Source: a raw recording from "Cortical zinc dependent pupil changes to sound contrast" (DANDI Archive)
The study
Awake head-fixed mice heard background sounds (dynamic random chords) of equal mean level but low or high contrast, a narrow or wide spread of sound levels, while auditory cortex was imaged and the pupil filmed. The authors ask whether contrast changes pupil diameter and whether this depends on synaptically released cortical zinc, using the extracellular zinc chelator ZX1, ACSF vehicle, and ZnT3 knockout mice.

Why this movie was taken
It is one trial of many, not chosen for its content. Wild-type C57BL/6J female AA0318, 46 days old, after ZX1 infusion into auditory cortex. Two-photon imaging of right auditory cortex, 5 frames/s, 0 to 33.8 s. GCaMP6f (viral, CaMKII promoter, mainly excitatory neurons) brightens as calcium rises with firing. Left: fluorescence. Right: dF/F against each pixel's 25th percentile in the clip, black -6.7% to white +190.2%; field-wide mottling there can be depth shift. No sound 0-4 s; high-contrast chords (40-70 dB) 4-14 s; low-contrast chords (50-60 dB) 14-24 s; no sound afterwards. Motion-corrected by the authors, smoothed over three frames. Scale not recorded, orientation uncertain; no pupil trace is given for this trial.

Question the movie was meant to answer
Does activity of the labelled cells change with sound onset, contrast switch or sound offset under ZX1, and if so, when and in which cells?

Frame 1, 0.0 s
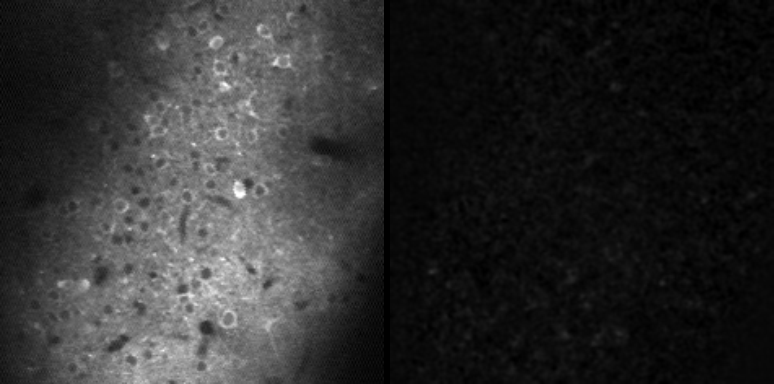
Excitatory neurons of the mouse's right auditory cortex are near their baseline calcium, in silence, four seconds before the chords begin. GCaMP6f fills the cytoplasm and is largely kept out of the nucleus, so healthy somata appear as rings, set in a glowing neuropil of dendrites and axons. Round dark gaps are probably cell bodies with little or no indicator, and the elongated ones blood vessels. One soma near the centre is bright throughout, perhaps from strong expression or high resting calcium; its brightness alone does not show that it is firing.

Sound reaches these cells through the thalamus and local circuits. When they fire, calcium enters through voltage-gated channels, and GCaMP6f reports it with a decay of several hundred milliseconds. In other work, many glutamatergic terminals here co-release zinc, loaded into vesicles by ZnT3, which modulates NMDA and other receptors and shapes cortical gain. ZX1 should now be binding that extracellular zinc, so the trial probes sound and contrast responses without much of it, though a single trial cannot isolate zinc's effect.

At present dF/F is almost uniformly low, with only a few faint, small patches, mostly in the lower half of the labelled region. No coordinated activity is evident, but silence does not preclude spontaneous firing before onset.

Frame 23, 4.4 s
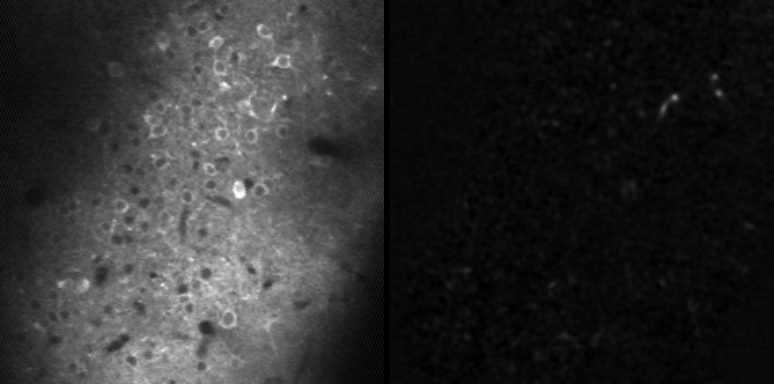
A few fine neuronal processes take up calcium within the first 0.4 s of high-contrast chords, and the persistently bright central soma starts to rise with them, while nearly all other somata stay near baseline. A short curved process ending in a brighter swelling, with two separate bright points nearby, lights up at the upper right edge of the densely labelled region: dim at 3.6 s, clear by 4.0 s and near 57% dF/F at 4.4 s. These could be pieces of one dendrite or axon crossing the plane, its soma elsewhere, carrying spike-driven calcium entry or, in a dendrite, local synaptic input. The bright soma gains about 16 percentage points between 3.8 and 4.4 s.

The cortex also jolts briefly through the plane around 3.8-4.2 s, perhaps from a small sound-triggered movement; in other mice, tones can evoke whisker and body twitches [PMC13326863]. The process and the soma are still rising as the tissue settles back, and neither brightened at a similar depth in silence near 2 s, so calcium explains them better than displacement.

The timing fits a sparse sound-onset response, though one event cannot exclude coincidence: in silence, weaker clusters of points appeared at 0.8 s and again near 3.6 s. The neuropil hardly changes, so no population-wide onset response is visible yet.

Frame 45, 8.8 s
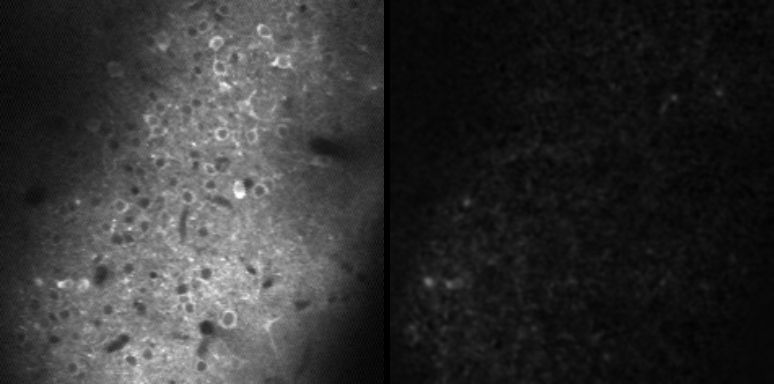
A small group of neurons at the lower left edge of the labelled region takes up calcium between 8.4 and 8.8 s, almost five seconds into unchanged high-contrast chords. One member of a bright pair of somata, a compact spot beside it and a separate point further up brighten in dF/F. The surrounding neuropil rises with them, by about 6% on average and most strongly near this group, so many axons and dendrites probably share input; the tissue lay at a similar depth around 7 s without any such rise. Particular chords, spontaneous activity or a change in arousal could each drive the burst; none can be singled out here.

The persistently bright soma peaks near 17% at 4.8-5.0 s and is back to about 5% by 5.6 s, its neighbours steady. This is the one soma whose rise clearly follows sound onset. The curved process falls away smoothly over the same second, as GCaMP6f does when calcium clears. Its partial return by 8.8 s weakens the case that it responds only to onset. From 5.8 to 8.0 s, most somata stay near baseline, without a sustained population response to the chords.

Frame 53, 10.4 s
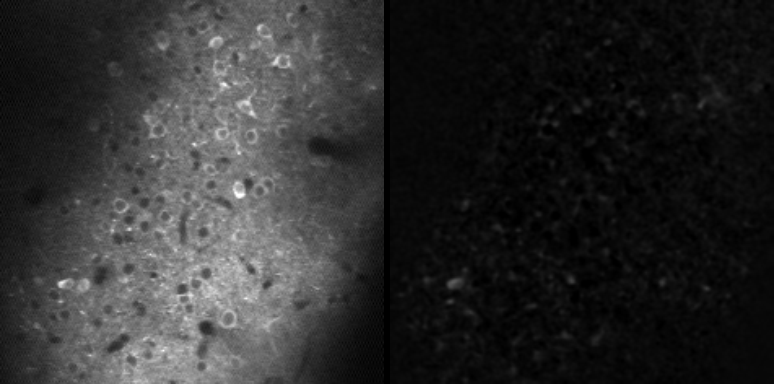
One soma of the lower-left pair is driven twice, with rises ending near 9.0 and 9.8 s, and then clears calcium gradually, still at about 45% dF/F by 10.4 s. The dip near 9.2 s between the peaks points to two bursts rather than one. The compact spot beside it, the separate point further up, and the curved process and its companion points across the field follow the same double peak, as does the neuropil, most strongly around this soma. The small spots fall within 0.4-0.8 s, sooner than the soma, as expected if thin structures clear calcium faster.

Shared synaptic input or an arousal change reaching distant cells could synchronise them. Displacement is a weaker explanation for the peaks: near 4.4 and 7.2 s the tissue lay at a similar depth with the neuropil quiet. A slight shift does follow, as dark soma-sized patches and rings spread through dF/F at 10.2-10.4 s, and it may hasten the final declines.

The high-contrast chords continue unchanged, so this is not a response to a new sound condition, and most somata show no clear sustained rise.

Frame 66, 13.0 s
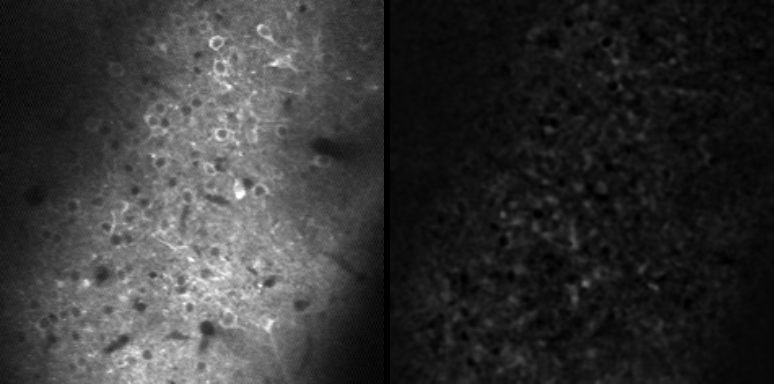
The cortex drifts through the imaging plane from about 11.2 to 12.8 s, and the neuropil then brightens abruptly at 13.0 s. The lower-left soma fades to about 20% by 11.0 s and reaches baseline by 12.4 s, as expected if firing stopped, although its slightly smaller outline shows that the shift contributes late on. Its partner keeps much the same brightness. The curved process at the upper right lights again near 12.0 s, to about half its onset peak, a third brief event during the chords.

From 12.2 s, rings of cytoplasm give way to other cell outlines, and branching processes come into focus across the lower half. A bright bar in dF/F lies where the dark, vertical vessel was, so labelled neuropil has probably replaced it there; it is not a calcium event. Posture change, locomotion or grooming could move the brain this way, though none is visible here.

Between 12.8 and 13.0 s the neuropil rises from about 4% to 10% across the field, while the plane barely moves. Shared synaptic activity, perhaps with arousal, explains this better than the drift, which had left the neuropil near 2%. It precedes the contrast switch at 14 s, so the switch cannot explain it.

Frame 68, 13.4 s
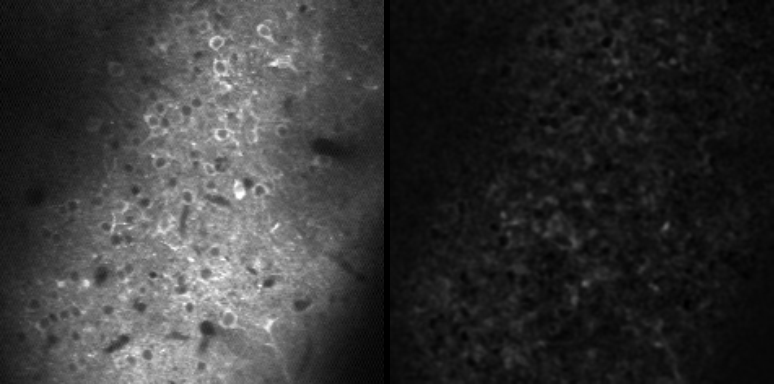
A wave of calcium probably passes through the labelled neuropil, with no single soma dominating. Neuropil dF/F climbs to about 14% at 13.2 s, its highest so far, and falls only to 11% by 13.4 s. It is spread across the whole labelled band, strongest in the lower part, as expected if many axons and dendrites are briefly active together. Shared cortical drive or a change in arousal could produce it; the chords have not changed.

The cortex meanwhile starts back toward its earlier depth. The dark vertical vessel sharpens again in raw fluorescence while the bar over it in dF/F weakens; a vessel carries no GCaMP6f, so this reversal supports displaced neuropil as the source of the bar. Displacement does not account for the wider brightening, because the neuropil stayed near 2% when the plane lay this far off at 12.2-12.6 s.

A short process to the right of and below the persistently bright soma emerges at 13.2 s and is clearer at 13.4 s in both raw fluorescence and dF/F. It is probably a dendritic or axonal segment taking up calcium with the neuropil, or one just entering the plane. The high-contrast chords still have 0.6 s to run, so none of this answers the switch.

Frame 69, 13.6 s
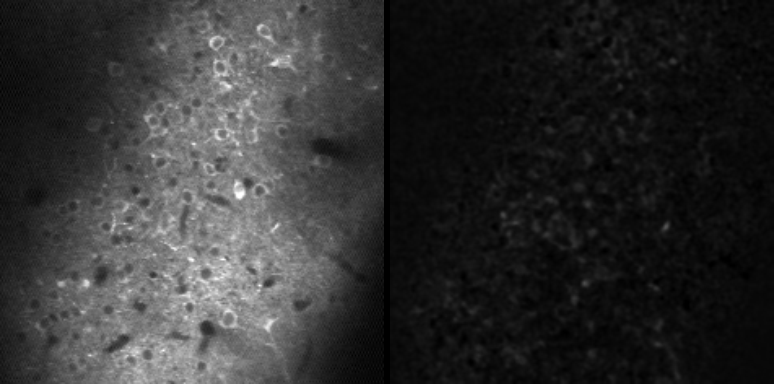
The shared neuropil calcium is clearing, and the labelled neurons approach the contrast switch close to baseline, with no new burst. Mean neuropil dF/F drops from about 11% to 5% in 0.2 s across the whole field, while cell outlines change little. A fall this fast in so many places fits thin axons and dendrites clearing calcium after a brief shared event better than a tissue shift. The cortex also moves slightly back, which helps the rings and patches in the lower half fade, but it remains displaced from its depth at the start of the chords.

The lower-left pair of somata remains visible in raw fluorescence and its weak dF/F falls with the neuropil, so neither cell is firing strongly now.

The short process below the persistently bright soma outlasts the fading neuropil, as do a few small points. That slightly favours local calcium over displacement for the process, but three-frame smoothing makes 0.2 s too short to decide. With 0.4 s of high-contrast chords left, this falling level is the reference for the switch.

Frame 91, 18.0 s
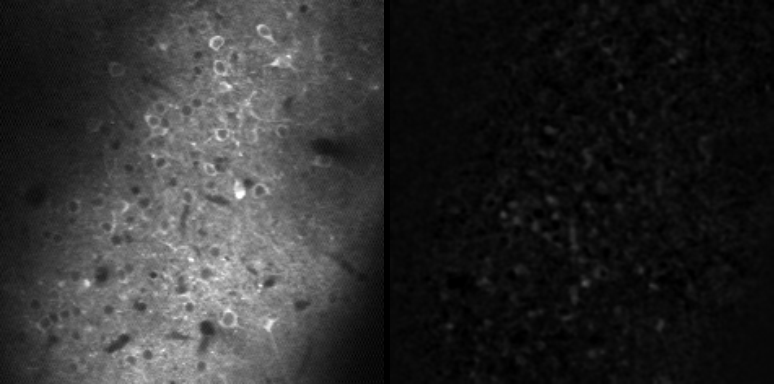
The labelled neurons pass from high- to low-contrast chords at 14 s without an immediate population response. At 14.4 s somata and neuropil are quieter in dF/F than just before the switch, and no cell body lights up strongly over the next few seconds. The neuropil then swells from 14.8 s, peaks near 8% at 15.4 s and is back to about 2% by 16.2 s, most strongly in the upper part of the labelled region. The plane is almost steady meanwhile, so weak shared calcium entry explains it better than a depth change. Beginning 0.8 s after the switch, it could be a slow response, but similar neuropil events arose earlier with no change in the chords, so one trial cannot link it to contrast.

From about 16 s the cortex drifts slowly in depth again. Small soma-sized patches and dark spots persist to 18.0 s, the bar over the vertical vessel returns, and the left member of the lower-left pair fades in raw fluorescence. The patches are therefore better read as neuropil or cytoplasm replacing dark cell bodies than as firing. The curved process at the upper right flickers once more near 17.6 s.

The short process below the persistently bright soma is gone by 14.4 s. Sparse or brief responses to the switch could still be missed.

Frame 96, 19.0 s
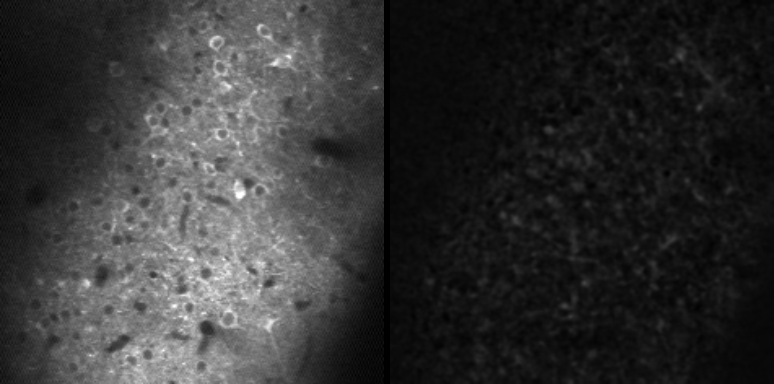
The labelled neuropil is gaining calcium broadly midway through the low-contrast chords, though no soma yet shows a clear burst. From 18.4 to 19.0 s mean neuropil dF/F climbs from about 3% to 8%, and the soma-sized patches stand out less against it. The cortex stays displaced, as the bar over the vertical vessel shows, but it is nearly steady: at the same depth from 17.6 to 18.2 s the neuropil held at about 2%. Shared synaptic input or rising arousal therefore explains the change better than further displacement.

Fine processes emerge right of and below the persistently bright soma and stay to 19.0 s, when a faint star-like branching structure joins them at the upper right, close to where the curved process lit at sound onset. They are probably dendrites or axons taking up calcium with the neuropil, although small changes of focus may help. A faint arc beside the large dark vessel at the right strengthens until 18.4 s, then gives way to a dark spot, which fits slight displacement at a vessel edge better than calcium.

The chords have been unchanged for almost five seconds, so the contrast switch is an unlikely direct cause.

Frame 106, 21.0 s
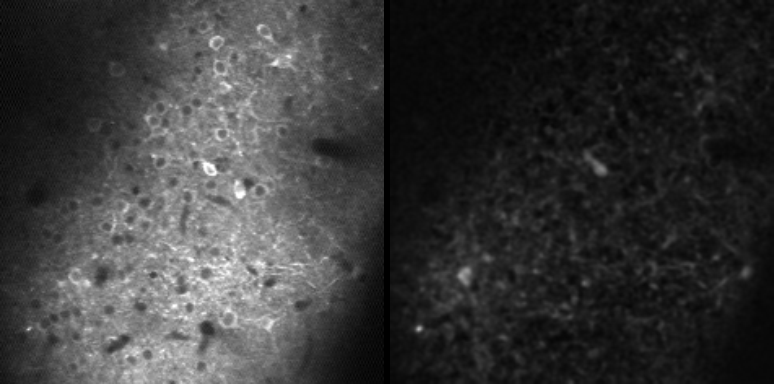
Two excitatory neurons start calcium responses almost together at about 19.4-19.6 s. One lies just up and left of the persistently bright soma: its cytoplasmic ring brightens in place in raw fluorescence, a short attached process, probably a proximal dendrite, lights with it, and it holds near 55% dF/F before climbing past 70% by 21.0 s. One brief burst should have decayed noticeably over 1.4 s, so firing is probably repeated. The other signal is a compact body at the right edge of the labelled region, probably a soma, with fine branches converging on it; both brighten to 20.0-20.2 s, partly subside, then strengthen again. A beaded process lower down lights with the first rise.

At 20.8 s a third neuron, lying above and between the lower-left pair, suddenly shows a cytoplasmic ring where there had been only a dark cell body. It reaches about 93% by 21.0 s while the pair beside it keeps its outlines, so this is calcium entry rather than focus. A compact spot at the edge appears at 20.6 s, and the neuropil rises to about 13%, strongest around this cell, so shared local input could recruit them.

These events, over five seconds after the switch, look sparse and nested in broad neuropil activity rather than switch-locked.

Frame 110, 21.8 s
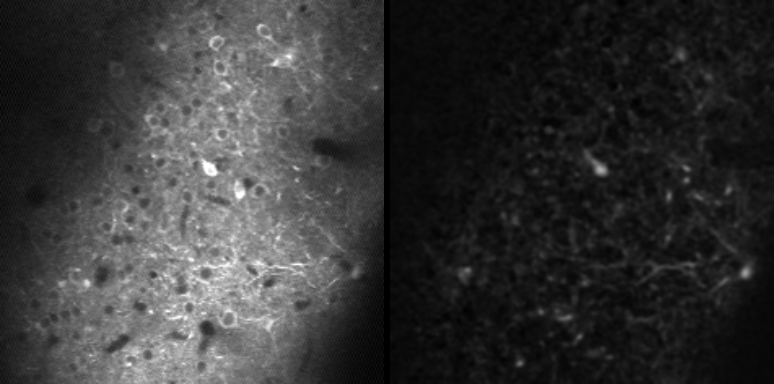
The right-edge neuron probably fires again, its branches lighting with it. Its compact body, which had dipped to about 32% dF/F, climbs to 85% between 20.6 and 21.8 s, while the fine processes converging on it sharpen in both dF/F and raw fluorescence. Firing that spreads into dendrites could light them together, but their connection is not fully resolved and the plane is drifting slowly.

The neuron above and between the lower-left pair peaks at 21.2 s near 116% and falls to about 44% by 21.8 s. The pair beside it keeps its outlines in raw fluorescence, and the fall over several hundred milliseconds matches GCaMP6f, so this is a brief burst ending rather than a cell leaving the plane. The edge spot had faded by about 21.2 s, and the neuropil, which also peaked at 21.2 s, declines from about 14% to 10%. Their shared timing suggests common local input.

The central neuron and its attached process still brighten, more than two seconds after onset. Repeated firing remains likely, but its dark nucleus fills in, suggesting that the plane is crossing its cytoplasm, so this late rise is less certain than the onset.

The low-contrast chords continue unchanged, and somatic activity remains sparse.

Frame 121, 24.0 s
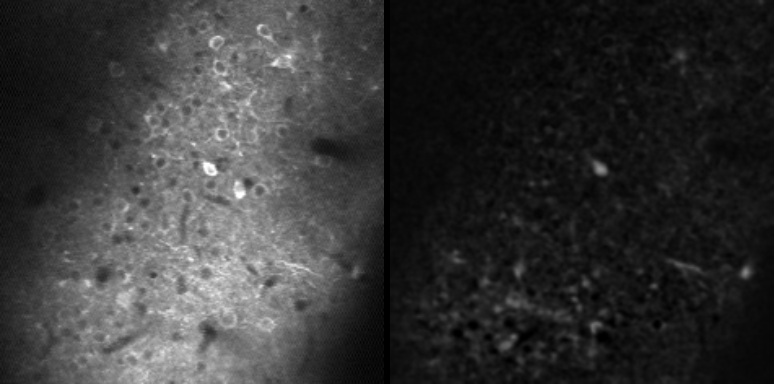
The neuron just up and left of the persistently bright soma holds raised calcium for more than four seconds, well beyond one GCaMP6f decay, so repeated firing still seems likely. It changes little until 23.6 s, then weakens by 24.0 s as its attached process fades and its dark nucleus reappears. Slower firing could do this, but so could the plane leaving the brighter cytoplasm.

At the right edge the compact body stays bright while its fine branches fade gradually. Dendritic calcium may be clearing sooner than somatic calcium, or the branches may be leaving focus. The lower-left soma is back at baseline by 22.2 s. A small elongated patch in the lower left half brightens at 23.6 s and persists, too ambiguous to call firing.

At 24.0 s dark soma-sized holes, patches and a fine process appear abruptly in the lower half, where raw outlines also change. This is probably rapid tissue movement. It coincides with sound offset, so it could mask or mimic an offset response.

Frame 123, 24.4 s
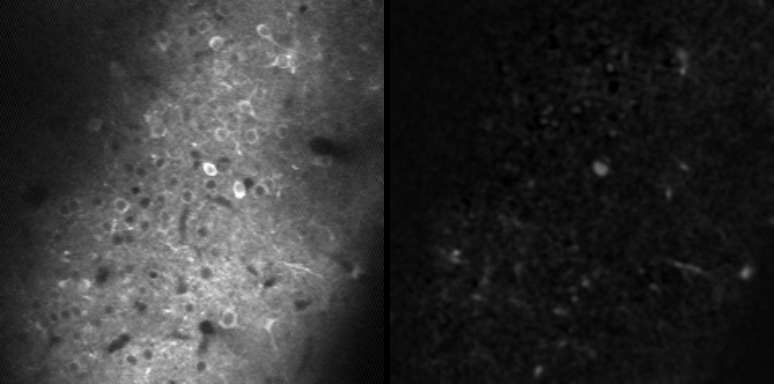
The labelled neurons show no population-wide offset response in the first 0.4 s of silence, and the cortex is still moving through the plane. The patches and dark soma-sized holes of the lower half fade by 24.2-24.4 s, while dark spots and small rings appear in the upper half, where several somata lose or change their outlines in raw fluorescence. Opposite changes in two regions suit a tilt or uneven displacement better than firing.

A tight cluster of points at the lower left edge, faint at 24.0 s, brightens at 24.2 s and remains at 24.4 s. It may be a dendrite or group of boutons taking up calcium. Smoothing blurs its onset around sound offset, and structures entering focus could look the same.

The central neuron keeps raised calcium, but its attached process is gone and its soma dims slightly, its dark nucleus plain again. The right-edge body and its branches persist, slightly weaker. Both neurons' responses began during sound, so neither is an offset response.

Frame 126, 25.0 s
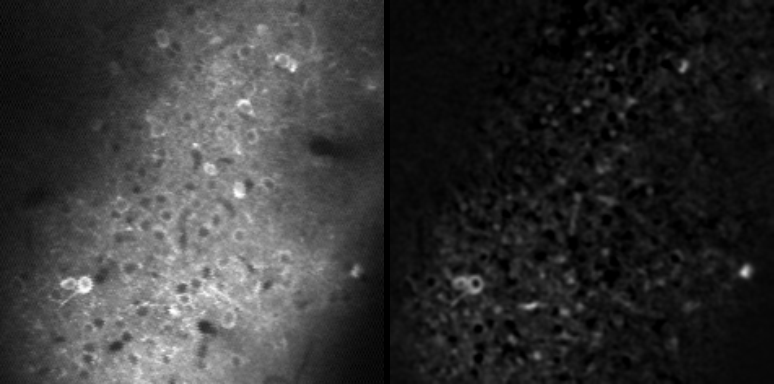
The cortex makes another rapid shift through the imaging plane 0.6-1.0 s after sound offset, opposite to its slow drift during the chords, with possible firing in a few neurons but no clear population response. From 24.6 s, dark cell bodies and fine processes spread together through dF/F, the bar returns over the vertical vessel, and many somata change their outlines in raw fluorescence. The neuropil had dropped to about 3% by 24.8 s, then rises to 8% at 25.0 s; whether this is calcium cannot be told yet.

The lower-left pair brightens steeply from 24.6 to 25.0 s, showing cytoplasmic rings around dark nuclei and an attached process. Calcium entry during firing could do this, but the plane reaching the cells' middles is at least as likely, since so many other outlines change at once.

The central neuron dims sharply in both signals by 24.8 s; displacement probably adds to any calcium decay. The right-edge body more than doubles to a peak at 24.8 s and begins to fall by 25.0 s, though its branches had faded by 24.6 s. Renewed firing is possible, but so sharp a peak during the fastest movement may be the body passing through focus. The edge cluster also fades by 24.6 s, leaving little support for an offset response there.

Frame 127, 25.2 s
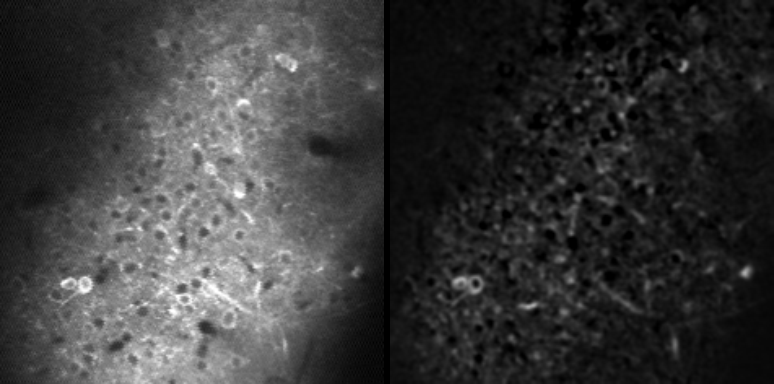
The neuropil brightens broadly 1.2 s after sound offset, to about 13% dF/F, while the cortex lies far from its usual plane. Long, oblique dendrites or axons emerge across the lower right in both raw fluorescence and dF/F, the bar over the vertical vessel strengthens, and dark cell bodies stand out more, some with brighter rims. This is not a return to the planes seen near 13.0 and 19.0 s: the cell outlines match those poorly, because the tissue has moved the opposite way, into a plane not seen before in the trial. Shared input or arousal could add calcium to the neuropil, but without a comparable plane it cannot be separated from displacement here.

The lower-left pair stays bright without climbing much further, its nuclei still dark. Firing remains possible, but the new depth alone could hold these cells in focus. The right-edge body dims in both signals, through falling calcium or displacement, which leaves renewed firing at offset less well supported. No other soma shows a convincing burst.

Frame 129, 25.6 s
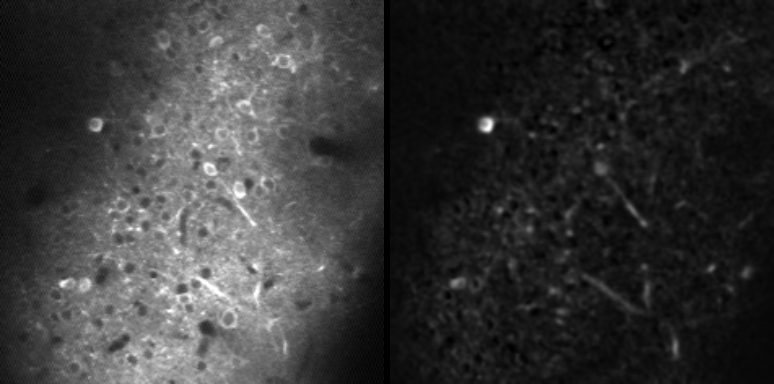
A neuron beyond the upper-left edge of the densely labelled region fires now, about 1.4-1.6 s after sound offset. Its soma, indistinct at 25.2 s, reaches about 60% dF/F at 25.4 s and stands out strongly in both raw fluorescence and dF/F by 25.6 s. Meanwhile the plane comes part of the way back: the vertical vessel darkens again, its bar disappears, and ringed somata reappear in the upper half. This cell was inconspicuous at every depth the plane has crossed so far, so calcium entry explains its brightening better than displacement. Spontaneous firing, arousal or a late offset response could each drive it.

The neuropil stays near 11% although the vessel has recovered, so part of the broad rise that began at 25.0 s is probably calcium in many axons and dendrites, and this neuron started firing within it.

The central neuron regains dF/F, to about 60%, and a process running from near it, beneath the persistently bright soma, sharpens. It may be that neuron's dendrite, though continuity is unproven. The lower-left pair's right member dims as the plane moves back, so its brightness was probably partly positional. The oblique lower-right processes outlast the bar; dendritic or axonal calcium may contribute.

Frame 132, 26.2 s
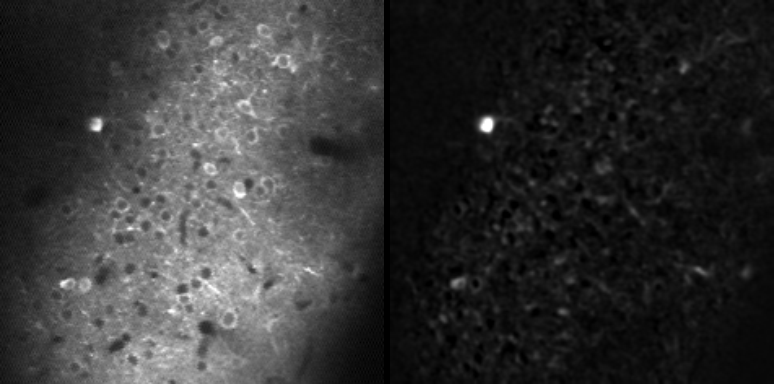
The neuron beyond the upper-left edge keeps raised calcium while the rest of the labelled tissue quietens. Its soma brightens further in dF/F through 26.0-26.2 s, reaching the top of the display range, so firing has probably continued or repeated since onset. Its dark nucleus fills in as well, so the plane may be moving off the cell's middle toward its cytoplasmic cap, which makes the late rise less certain than the onset.

The neuropil holds at 11-12% until 26.0 s and then falls to about 7% by 26.2 s, as if a second of shared activity were ending. The cortex is shifting away again at the same time: the vertical vessel stays dark, but many somata change their outlines between 25.8 and 26.2 s. The oblique lower-right processes and the one beneath the persistently bright soma fade in both signals, and the central neuron dims too. Falling calcium and loss of focus therefore cannot be separated for these structures.

The brighter member of the lower-left pair dims little. A short branched process at the lower right appears by 26.0 s, too ambiguous to call active. Two seconds after offset, somatic activity remains sparse, with the neuropil event fading.

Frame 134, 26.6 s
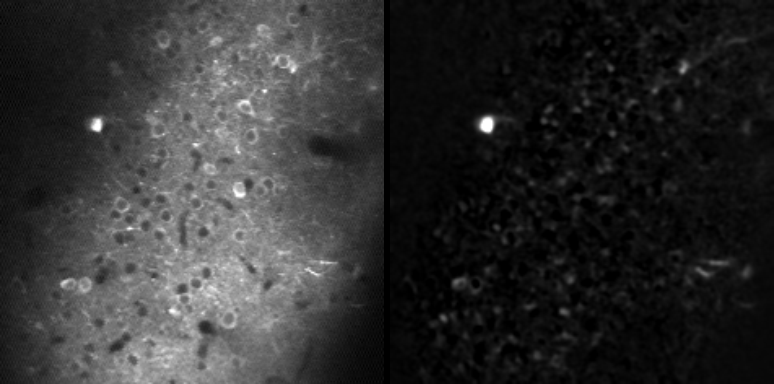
The neuron beyond the upper-left edge still holds high calcium about a second after it lit up, and a thin process reaching from it toward the densely labelled tissue becomes slightly clearer by 26.4 s. This is probably its dendrite carrying spike-driven calcium, which strengthens the case for repeated firing. Its dF/F is at the display ceiling, so any further rise would be hidden.

The cortex is again far from its usual plane, with dark cell bodies and rings through dF/F and many changed outlines. Yet the neuropil falls from about 7% to 2%. Large displacement alone therefore does not brighten the neuropil, which supports shared calcium entry in the broad rise of 25.0-26.0 s.

At the lower right, the branched process gains a second arm at 26.4 s that brightens by 26.6 s in both signals. A curved process ending in a swelling strengthens at the upper right, beside a different soma from the process that lit at 4.4 s. Local calcium is possible, but both gains coincide with the shift, so coming into focus is the likelier cause.

The central neuron and the process beneath the persistently bright soma have almost faded, and the lower-left pair dims a little. No population response remains 2.6 s after offset.

